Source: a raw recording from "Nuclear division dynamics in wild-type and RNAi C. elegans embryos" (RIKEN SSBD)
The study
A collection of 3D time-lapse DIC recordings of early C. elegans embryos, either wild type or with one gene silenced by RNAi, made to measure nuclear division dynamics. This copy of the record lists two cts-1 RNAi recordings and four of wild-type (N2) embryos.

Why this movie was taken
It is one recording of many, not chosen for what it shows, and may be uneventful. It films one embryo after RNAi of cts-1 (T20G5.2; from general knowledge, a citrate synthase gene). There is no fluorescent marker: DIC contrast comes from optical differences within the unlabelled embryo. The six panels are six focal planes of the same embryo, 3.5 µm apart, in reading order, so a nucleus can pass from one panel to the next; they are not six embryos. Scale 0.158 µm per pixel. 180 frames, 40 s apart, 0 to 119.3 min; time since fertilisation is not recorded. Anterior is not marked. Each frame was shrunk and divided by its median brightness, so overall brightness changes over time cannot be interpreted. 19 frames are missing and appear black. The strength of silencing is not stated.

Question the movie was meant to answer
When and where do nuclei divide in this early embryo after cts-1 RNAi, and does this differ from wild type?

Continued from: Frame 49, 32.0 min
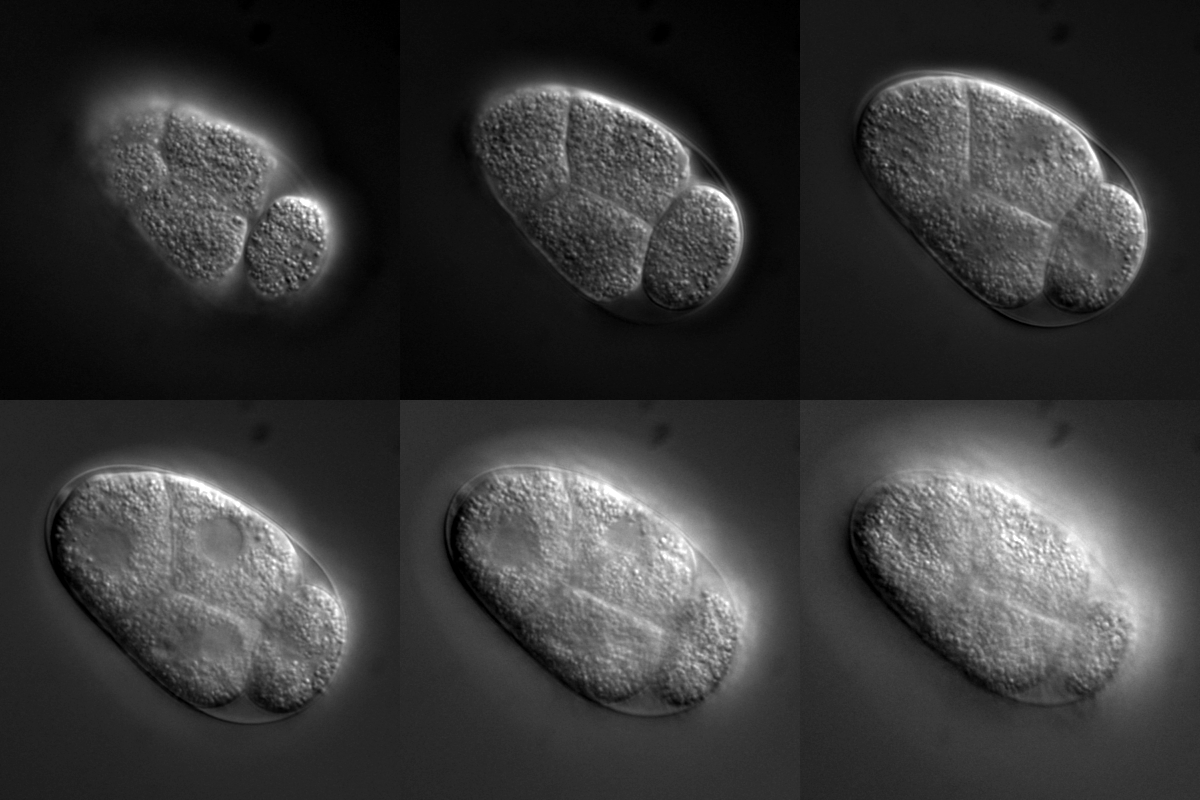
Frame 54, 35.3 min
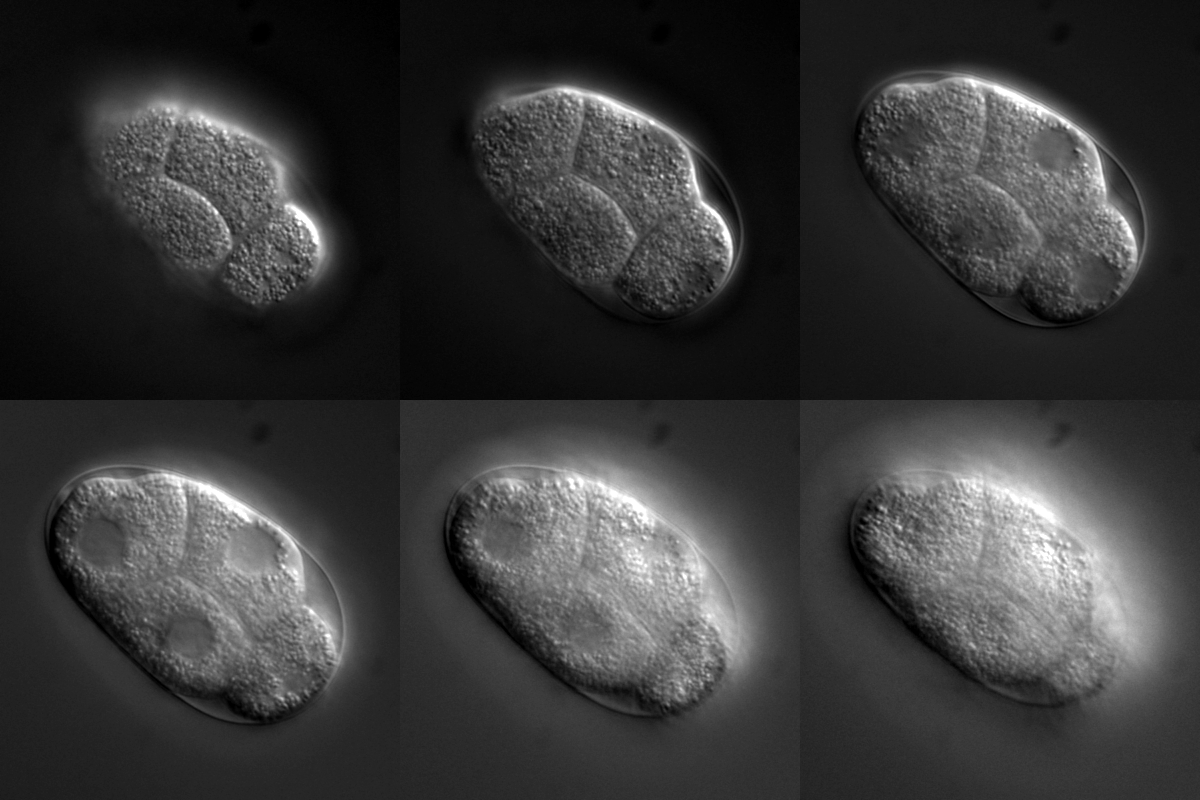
All four cells are between divisions, completing their nuclei while the contacts between them are remodelled. EMS, which left mitosis later, gains a round, distinct nucleus by about 33.3 min, and P2 shows a clearer nuclear zone that shifts from near its centre toward its posterior-ventral end. These changes fit nuclear import and microtubule-based positioning. The ABa and ABp nuclei stay smooth, so neither envelope has visibly broken down; ABp's nucleus drifts posteriorly.

EMS rounds up most clearly from 33.3 to 35.3 min, turning its nearly straight border with ABp into an arch that ABp drapes over. In the upper planes ABp extends toward P2, as P2 slides ventrally and a gap widens under the dorsal-posterior eggshell. EMS probably has higher cortical tension than its AB neighbours, which deform around it; its intact, recently rebuilt nucleus argues against mitotic rounding. The AB cells' cell-cycle lead and the cell arrangement still look normal after cts-1 RNAi.

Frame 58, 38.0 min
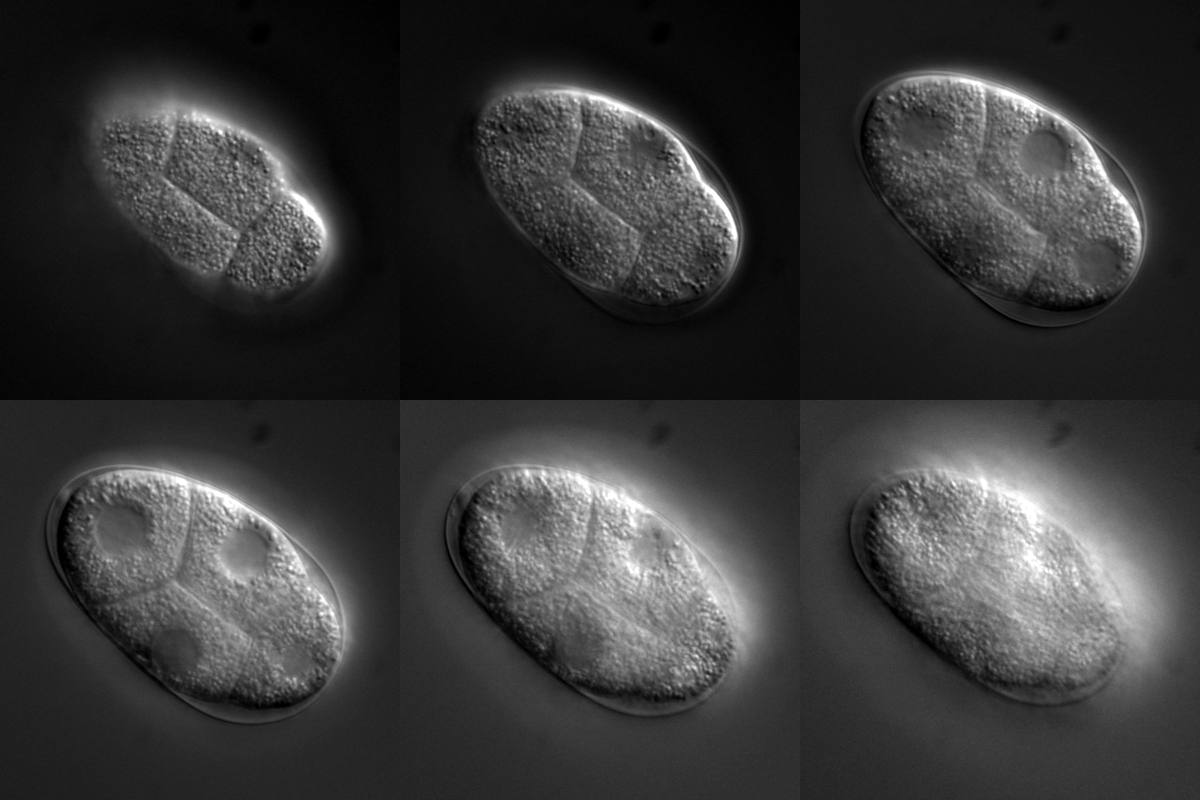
The embryo remains at four cells, with all nuclei intact, but tension among the cells is shifting and the AB daughters are probably approaching mitosis. EMS loses its rounded shape: its arch against ABp becomes angular by 36.0-36.7 min and nearly straight by 38.0 min, while its contact with P2 flattens. EMS's cortical tension has therefore probably fallen relative to its neighbours', or adhesion has spread the contacts. P2 also flattens and moves dorsally, partly filling the dorsal-posterior gap and opening more space ventrally.

ABa does the reverse, drawing back from the anterior eggshell and bulging into ABp and EMS by 38.0 min. This resembles AB before its division and may be early mitotic rounding. ABa's nucleus moves toward its cell centre, while ABp's becomes visible in a higher plane, consistent with growth or upward movement. EMS's nucleus shifts ventrally and P2's moves back from its ventral end, probably through microtubule forces. No spindle is visible, so cts-1 RNAi's effect on the third-round timing is still open.

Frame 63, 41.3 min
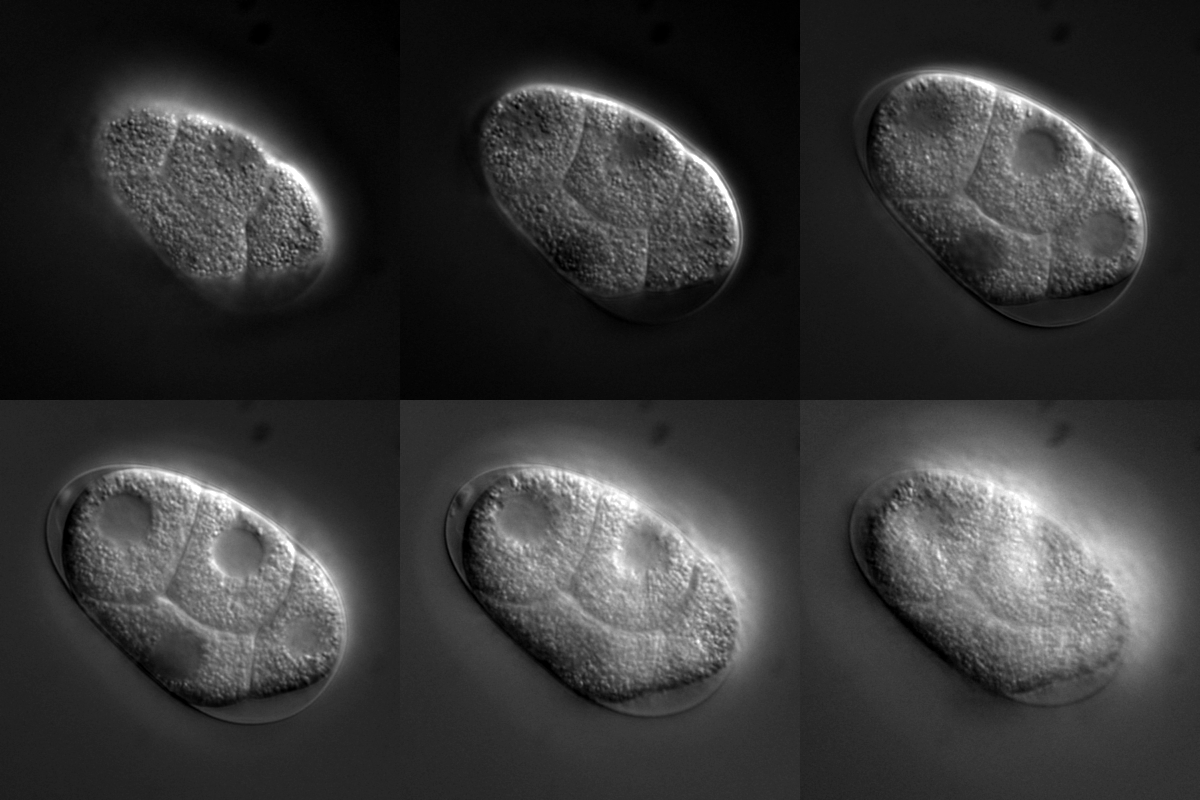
ABp is now the cell that rounds up, reversing the balance with EMS. Their nearly straight border begins to bow by 39.3 min, and from 40.0 min ABp makes a smooth bulge into EMS, which thins beneath it. This extends EMS's earlier loss of roundness and suggests that ABp's cortical tension now exceeds EMS's. ABp is probably approaching mitosis, although contact remodelling alone could also shift this balance.

P2 is pushed or pulled further dorsally, filling most of the dorsal-posterior gap, while EMS and P2 withdraw from the ventral-posterior eggshell. P2 keeps its contacts with ABp and EMS.

The ABa and ABp nuclei remain large and smooth-edged, and ABp's appears slightly larger, consistent with continued nuclear import before division. ABa's bulge into ABp has flattened, so its earlier shape change did not lead directly into visible mitosis. No envelope breakdown or spindle is evident in any cell, so third-round timing after cts-1 RNAi is still unresolved.

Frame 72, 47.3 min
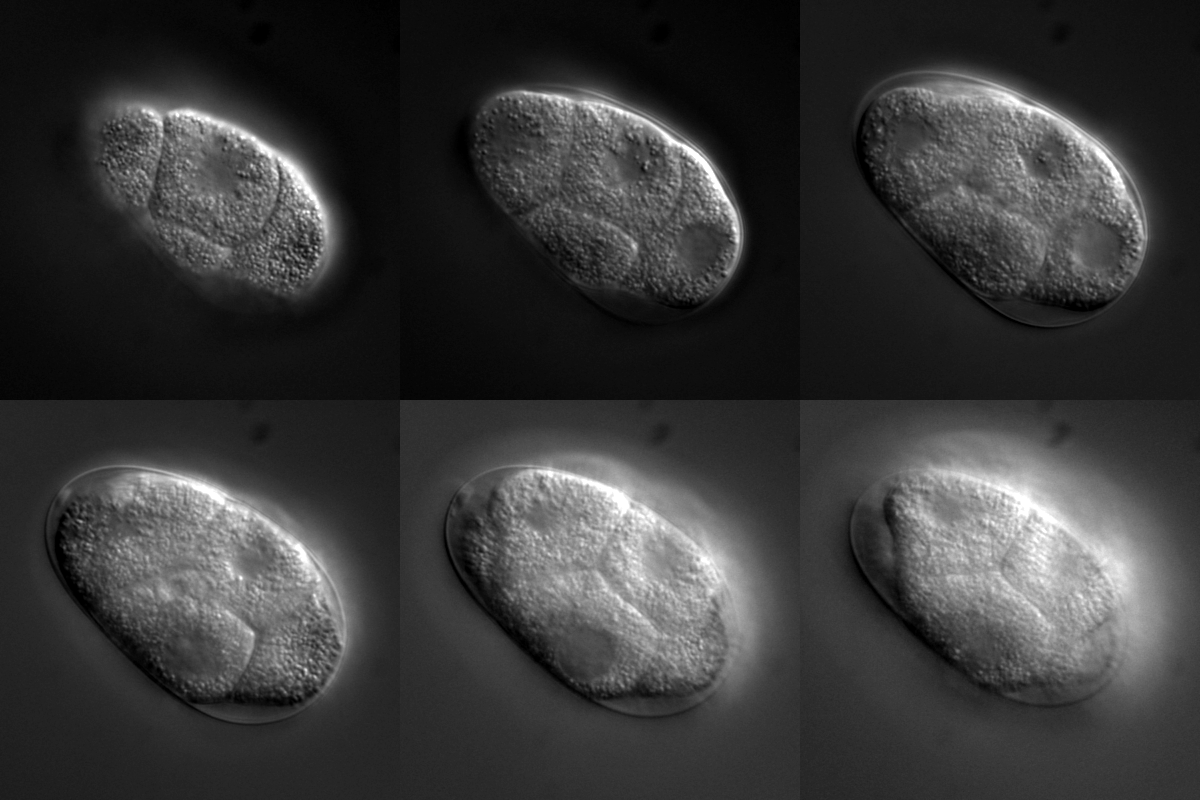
Both AB daughters have entered mitosis nearly together, ahead of EMS and P2. Their nuclei are still visible at 42.7 min, then roughen or fade by 43.3–45.3 min, so their envelopes probably broke down in that window. By 46.7–47.3 min each cell has diffuse clear zones in both upper and deeper planes, suggesting late-mitotic spindles directed largely through the imaging depth, along the left–right axis. Cleavage furrows are not resolved and would be nearly face-on here.

The ABa–ABp border comes to lie farther anterior in the upper planes than in the deepest one, so the two sides skew. In wild type, actomyosin-dependent chiral flow tilts these spindles and left daughters shift anteriorly. With this layout the upper side is probably left, giving normal handedness if the planes run from the viewer downward.

EMS now rounds into ABp, while P2 spreads into the ventral-posterior gap. EMS's intact nucleus moves deeper and P2's nearer the upper side; both remain smooth. AB's lead persists after cts-1 RNAi.

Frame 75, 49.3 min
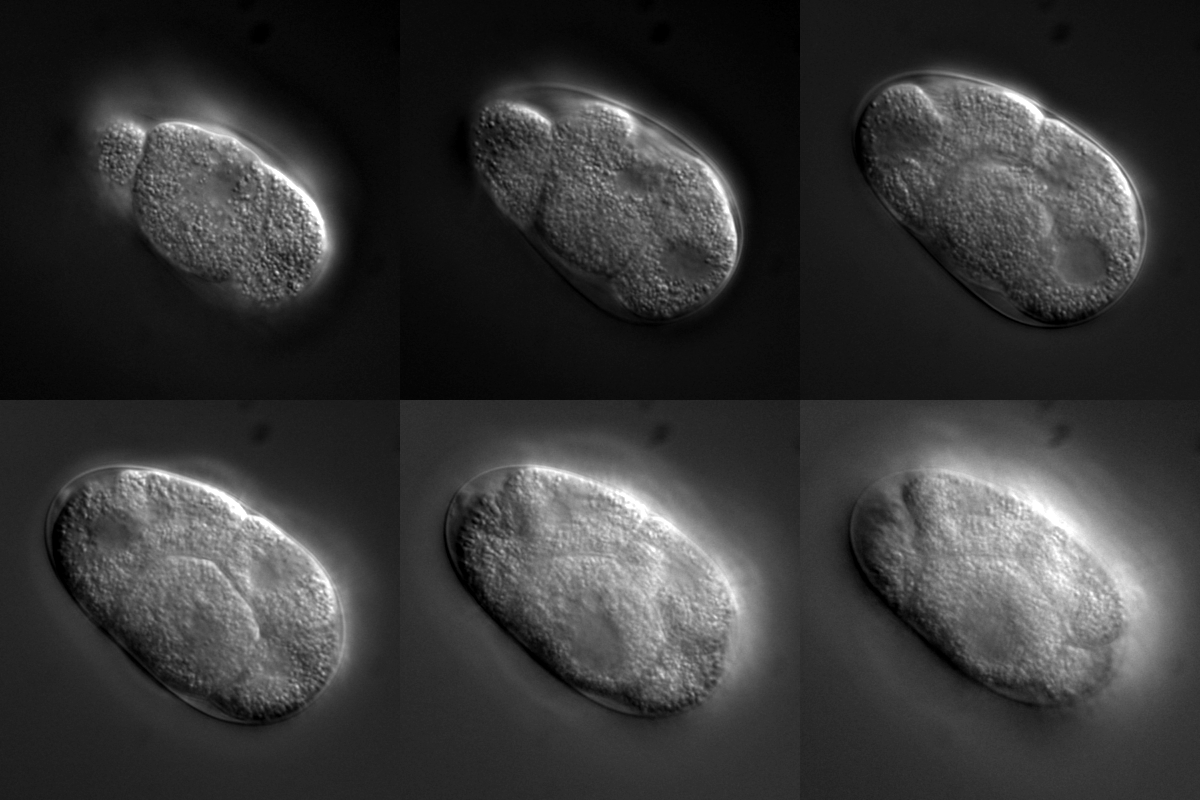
ABa and ABp are cleaving left from right, bringing the embryo to about six cells. By 49.3 min notches cut the dorsal surface in the upper and middle planes, setting off a rounded anterior lobe and a middle dorsal lobe. These fit ABal and, probably, ABar, with ABpl as the large upper cell. The posterior part in the upper planes belongs mostly to P2, and a clear patch beneath the dorsal-posterior surface in the deeper planes is probably ABpr. Clear patches in these regions are probably re-forming nuclei, but not every boundary can be followed, so closure may be incomplete.

The daughters also move apart. ABpl spreads ventrally over EMS by 48.0 min, hiding it in the uppermost planes, while ABal stays far anterior and granular cytoplasm fills the anterior gap in the deepest planes. This extends the earlier skew and fits normal chiral rearrangement, probably driven by cortical flow and spindle elongation within the eggshell.

EMS, now deeper, domes up against the AB daughters. Its nucleus is large but less sharply edged, perhaps nearing breakdown or just defocused. P2's nucleus stays smooth, so AB's lead persists. The pace has slowed further, though: these cleavages come about 23 min after AB's, against 14–15 min in four wild-type embryos.

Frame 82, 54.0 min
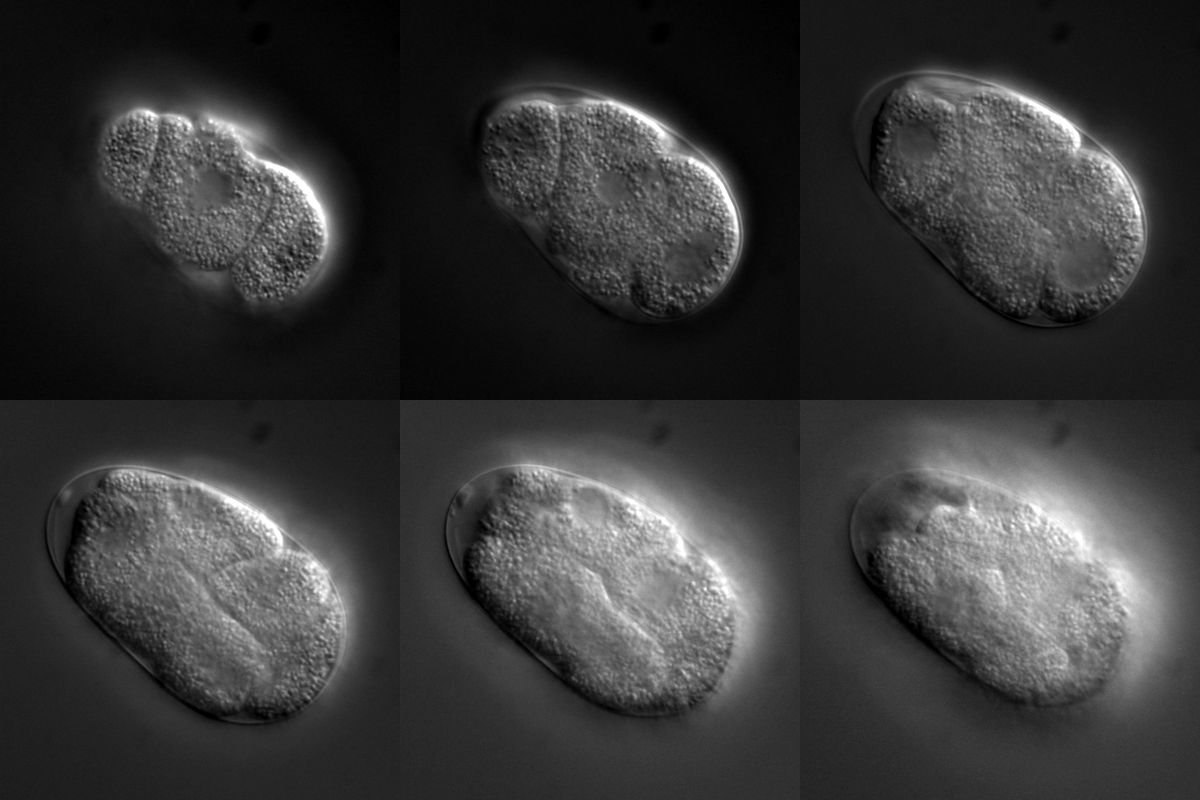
EMS has entered mitosis after the AB cells and before P2, keeping the normal order. Its large nuclear clearing fades by about 50.7–52.0 min, so its envelope has probably broken down. The domed cell then lengthens along the ventral side with a clear band along the embryo's long axis, consistent with a spindle elongating in anaphase. In wild type, Wnt and Src signals from P2 help orient this spindle. No furrow or separate E and MS cells are definite.

The four AB daughters regain round, clear nuclei: ABal's and ABpl's in upper planes, ABar's and ABpr's probably in deeper ones, so left–right cleavage is probably complete. They also pull together and away from the deep anterior eggshell, probably through cell contraction and adhesion.

P2's nucleus is large and intact. P2 fills the posterior end in the upper planes and rounds up, with deeper notches against ABpl and EMS, probably through rising cortical tension before division. Division order and axes look normal after cts-1 RNAi, although the embryo is running behind the wild-type pace.

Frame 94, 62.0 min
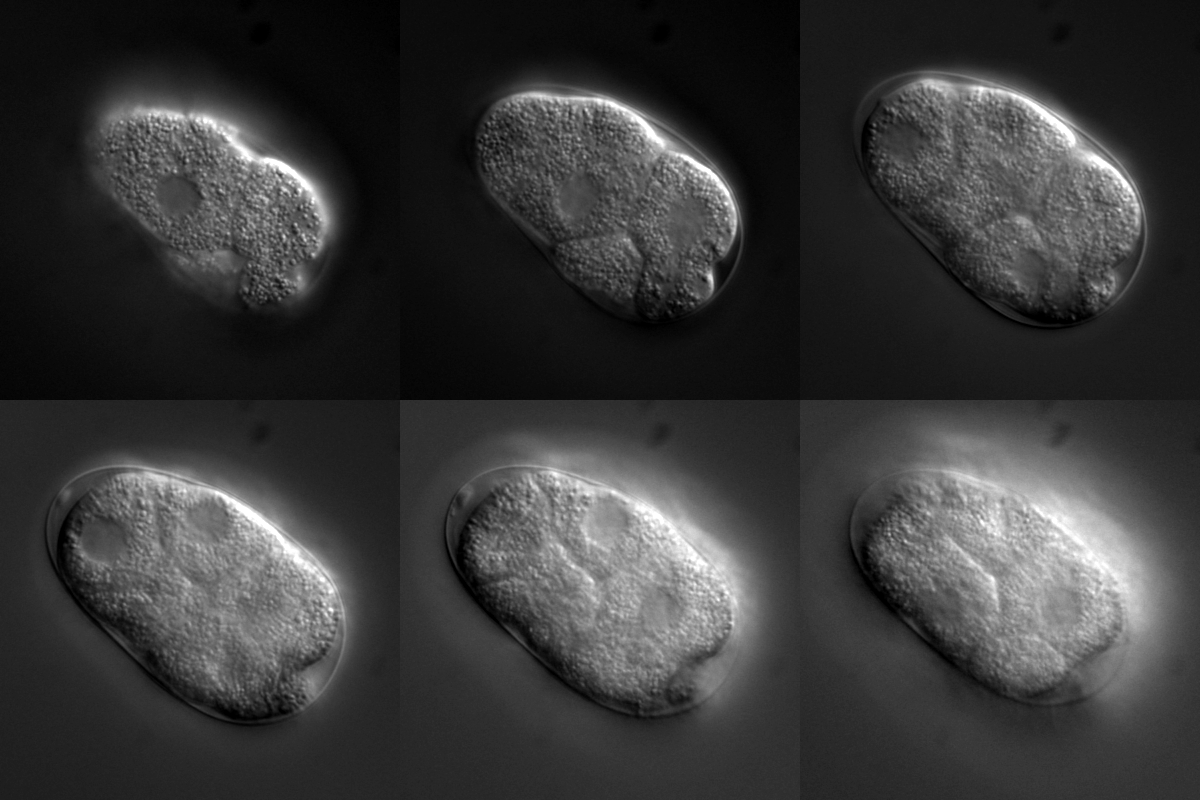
EMS has completed division, and P2 has begun its own several minutes later, taking the embryo from seven toward eight cells. By 56.7 min a boundary cuts EMS's clear band into a larger anterior cell, MS, and a rounded posterior cell, E, which reaches both the upper and the deepest planes. E then gains a distinct nucleus and flattens against its neighbours, as expected on leaving mitosis.

P2's nucleus shifts dorsally and loses its sharp edge, so its envelope probably broke down around 58–61 min. At 62.0 min a notch cuts its posterior flank, separating a larger dorsal lobe, prospective C, from a small ventral lobe beside E, prospective P3. Closure is not established. In wild type this germline division is also unequal.

ABal's border disappears from the upper planes and its nucleus moves deeper as the deep anterior gap fills, so ABal is probably sliding beneath an anteriorly and ventrally spreading ABpl. AB nuclei remain intact. Lineage order still looks normal after cts-1 RNAi.

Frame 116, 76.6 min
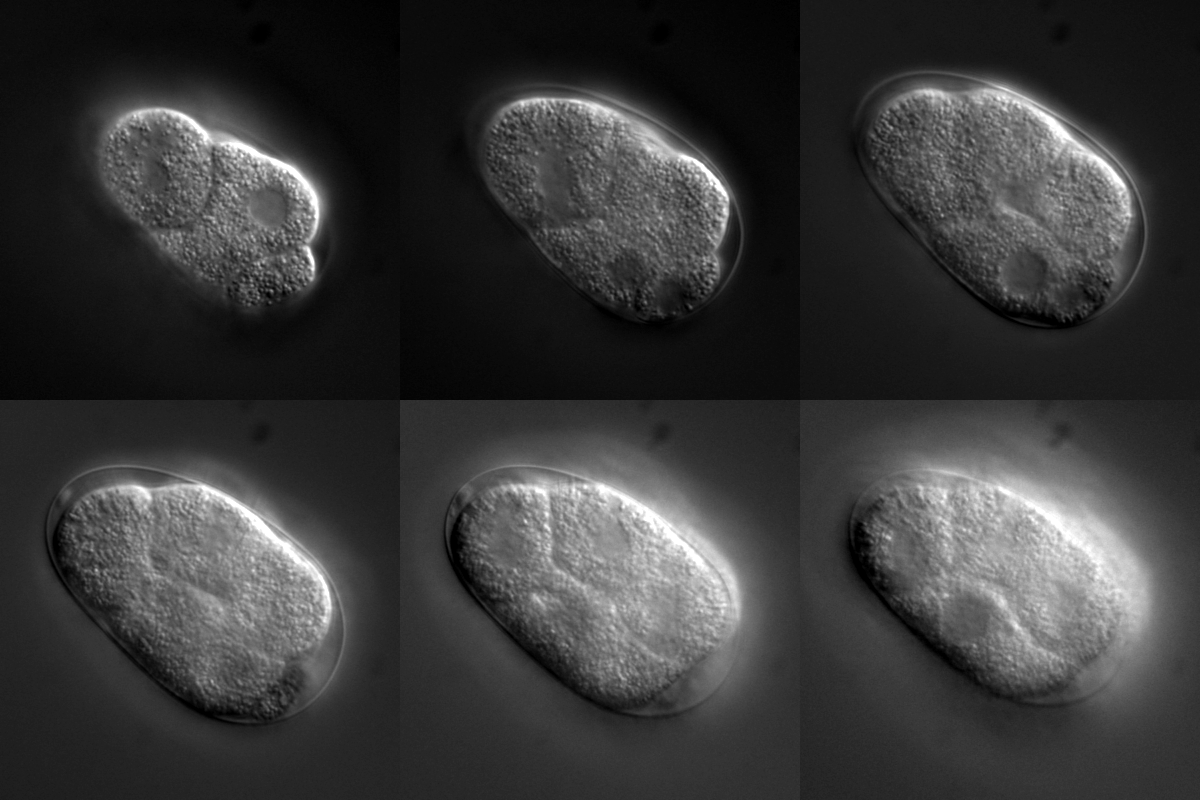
P2 has finished its unequal division, and the AB descendants are now starting their next mitosis. By 64.6 min a continuous boundary separates the larger C from P3, establishing eight cells. C's round nucleus clears progressively from 66.6 to 76.6 min, and P3 also gains one. The cleft between them narrows after 69.3 min, probably as cortical tension falls and adhesion spreads the contact.

ABpl keeps a large, smooth nucleus through 74.0 min; by 76.6 min only an ill-defined patch remains and the cell has rounded into a near-circle, consistent with envelope breakdown and mitotic rounding. Some deeper AB nuclei fade from about 74 min, suggesting near-synchronous entry. E's nucleus and MS's remain intact, so AB still leads.

About 29–34 min separate successive AB breakdowns, against 19–24 min in the previous cycle. Wild type does not lengthen its cycles this way: in four wild-type embryos these two AB cycles both last about 14–15 min. The slowing is therefore real and growing round by round. It is much milder in a second cts-1 RNAi embryo, about 15–19 min per cycle, so it may reflect variable knockdown, cooler recording or ill health of this embryo as much as the gene itself.

